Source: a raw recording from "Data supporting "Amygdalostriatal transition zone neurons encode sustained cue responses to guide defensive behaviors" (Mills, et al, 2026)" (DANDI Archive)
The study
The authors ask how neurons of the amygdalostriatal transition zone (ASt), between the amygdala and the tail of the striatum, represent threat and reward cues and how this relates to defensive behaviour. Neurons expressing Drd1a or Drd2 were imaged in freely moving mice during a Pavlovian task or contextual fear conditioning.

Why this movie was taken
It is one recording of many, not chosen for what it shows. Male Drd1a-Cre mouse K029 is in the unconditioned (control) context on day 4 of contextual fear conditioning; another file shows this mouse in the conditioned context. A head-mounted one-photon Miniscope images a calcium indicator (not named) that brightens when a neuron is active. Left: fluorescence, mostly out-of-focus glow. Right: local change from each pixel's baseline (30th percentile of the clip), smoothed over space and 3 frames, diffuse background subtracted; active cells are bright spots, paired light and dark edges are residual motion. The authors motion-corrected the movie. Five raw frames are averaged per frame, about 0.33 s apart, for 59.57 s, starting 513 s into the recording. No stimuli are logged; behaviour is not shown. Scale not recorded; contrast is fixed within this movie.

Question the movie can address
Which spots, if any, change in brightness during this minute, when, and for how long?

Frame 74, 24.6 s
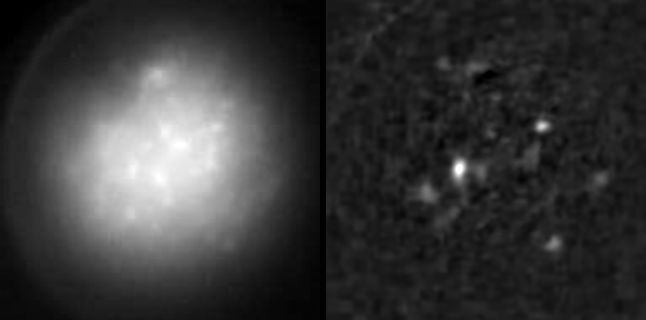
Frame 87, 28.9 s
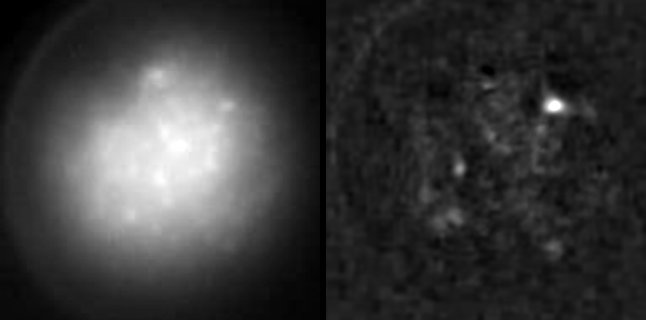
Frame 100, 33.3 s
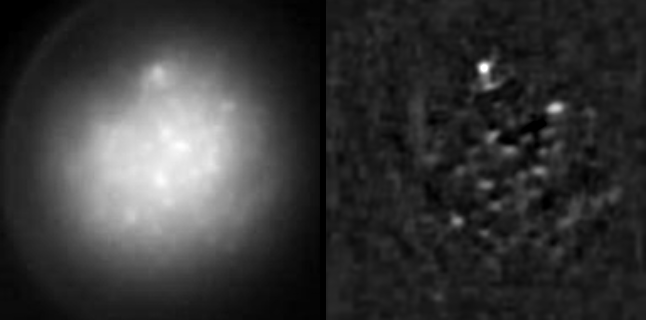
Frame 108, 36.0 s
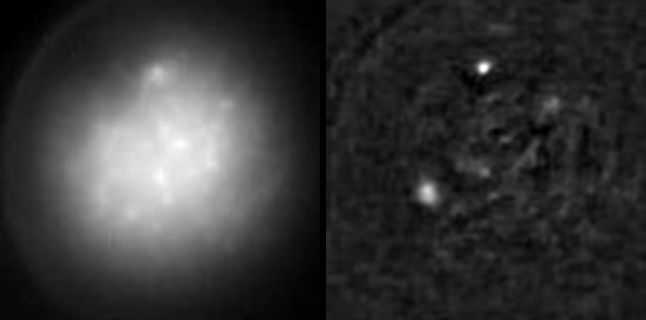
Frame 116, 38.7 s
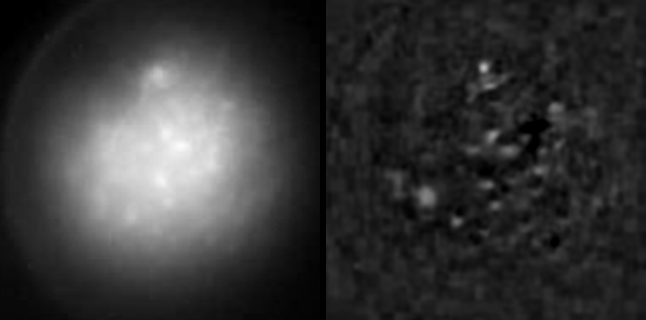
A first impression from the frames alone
The same three neurons are active together at about 24 s and again at about 54 s. At 24.6 s the inner-side neuron is bright while the lower-flank cell and the lower-margin neuron are both raised. At 54.2 s the same trio is raised again after the lull. At 2.4 s two of these sites (the lobe and the lower-margin cell) were also raised together. The notes report recurrence cell by cell but do not report that a particular combination returns. A recurring combination is what a small co-driven ensemble would produce. The lower-flank cell also fires without its partners at 34-36 s, so any coupling is partial, and with so few events chance is not excluded.

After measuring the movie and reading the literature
Three cells light up together twice
In one minute of a mouse in a safe box, three brain cells brightened within about three seconds of each other on two occasions thirty seconds apart, but other cells joined the second time and a repeat this good is about what chance gives when any three of the visible cells would have counted.

The test that a small ensemble needs came out against it. If any three visible cells could have been picked, a trio at least as correlated in onset as this one appears in 56% of circularly shifted data. The test that would settle it, the full 15-minute recording with behaviour, could not be run.

What the first reader saw is real. I re-registered the fluorescence panel and rebuilt the change signal; all three sites rise in both epochs by 8 to 24 robust SD of the field, with peaks within 3 px of the same positions. The flank cell lies near the inner one, so scattered light was the obvious worry, but discs at the same distance in other directions stay flat and the flank cell fires alone at 34-36 s. Residual motion barely correlates with the traces. Frame averaging blurs timing by about 0.33 s and cannot make the overlap.

The timing is looser than 'together'. Half-rises are 21.2, 23.1 and 24.0 s (lower, inner, flank), then 52.4, 53.3 and 53.6 s. Calcium signals decay over many seconds, so still frames exaggerate simultaneity. The second episode is not private to the trio: six of 11 scored cells start within about 3 s. The inner cell joins in 2 of 2 onsets, the lower in 2 of 3, the flank in 2 of 4.

Some results lean the other way. Had this trio been named beforehand, its onset correlation would have P 0.012. Inner and flank onsets correlate at 0.49 (uncorrected P 0.026). Two trios recur at a 3 s window, which is rare with my event list (P 0.014) but less so when dropped events are restored (0.077); the second trio rests on an onset I added by eye.

The same mouse's conditioned-context clip shows the same field. The lower cell fires at about 29 s, the inner at about 34.5 s, and a source 18 px from the flank site at 38-42 s. Trio onset correlation is 0.04 (P 0.24): 0 of 1 testable clips repeats it.

The source passages I found report no context or freezing effect on group activity and do not analyse spontaneous co-activity. In dorsal striatum, co-activity of D1 neurons is reported (PMC12844889), while sparse labelling shows changing subsets with low correlations (PMC11057506). My best reading, for this one mouse and minute, is sparse activity with one broader episode near 54 s. What causes that episode is untested.

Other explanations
1. Shared behavioural or arousal drive at 52-56 s, the trio being a subset. For: five onsets within 2 s and six within 3 s, with P 0.03-0.07 for six in 3 s but 0.06-0.12 for five in 2 s depending on the event list. Against: behaviour is not in this clip, so it cannot be tested here; the scripted source list gave P 0.34. About 22%.
2. A partial small ensemble, perhaps ordered lower-inner-flank. For: the same order in both epochs, P 0.012 for this trio if pre-named. Against: same order twice is 1 in 6 by chance; best-of-220 P 0.56; flank solo at 34 s; no onset correlation in the matched clip. About 8%.
3. Optical spill between inner and flank. Against: ring control, separate peaks, solo flank event. About 3%.
4. Motion, focus or display processing. Against: survives re-registration of the left panel without temporal smoothing, compact spots, low correlation with shift. About 2%.

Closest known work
Nearest opened: PMC12844889 (passages): dorsolateral striatal dSPNs are spontaneously co-active, more so among nearby pairs, measured against shuffled traces. Same kind of measurement in D1 cells; differs in region and in having full sessions rather than two episodes.
PMC11057506 (passages): sparsely labelled dorsal striatal neurons in freely moving mice are recruited moment by moment in distinct subsets, with low distance-independent correlations; warns of background contamination. Agrees best with this clip; differs in region and cell labelling.
PMC5087607 (Barbera 2016; could not be opened): known only from citations in the two above.
PMC13592531 (source, passages): same recordings, no co-activity analysis found.
Left as new: only that such overlap is visible in Drd1a ASt neurons in one minute of one mouse; no established coupling.

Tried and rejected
Spill from inner to flank: rejected by ring control. Motion: rejected by re-registration. Scripted source detection missed the flank event at 53 s, so it could not see the known case; its zero recurrences are not used. In the a check shuffle I dropped four weak or shift-linked onsets (158,68 at 15.8, 19.5, 49.5 s; 224,202 at 41.4 s) and added a flank onset at 0 s by eye; a check repeats it with those choices undone. The event window was chosen after seeing the data. At 4 s with all events kept, 4-5 trios recur (P 0.04-0.05 for that many) and this trio is only one of them. The 'trio at 2.4 s' was offered as two sites and stays so: flank and lower only.
Could not be run: the full 15-minute recording and the behaviour video are not available here.
Processing: five raw frames are averaged, which limits timing to about 0.33 s and cannot create a 1-3 s overlap; the 30th-percentile baseline can change offsets but not onsets; one-photon projection can merge cells at different depths into one spot, which is not excluded; the 60 s excerpt is the main limit on counting.

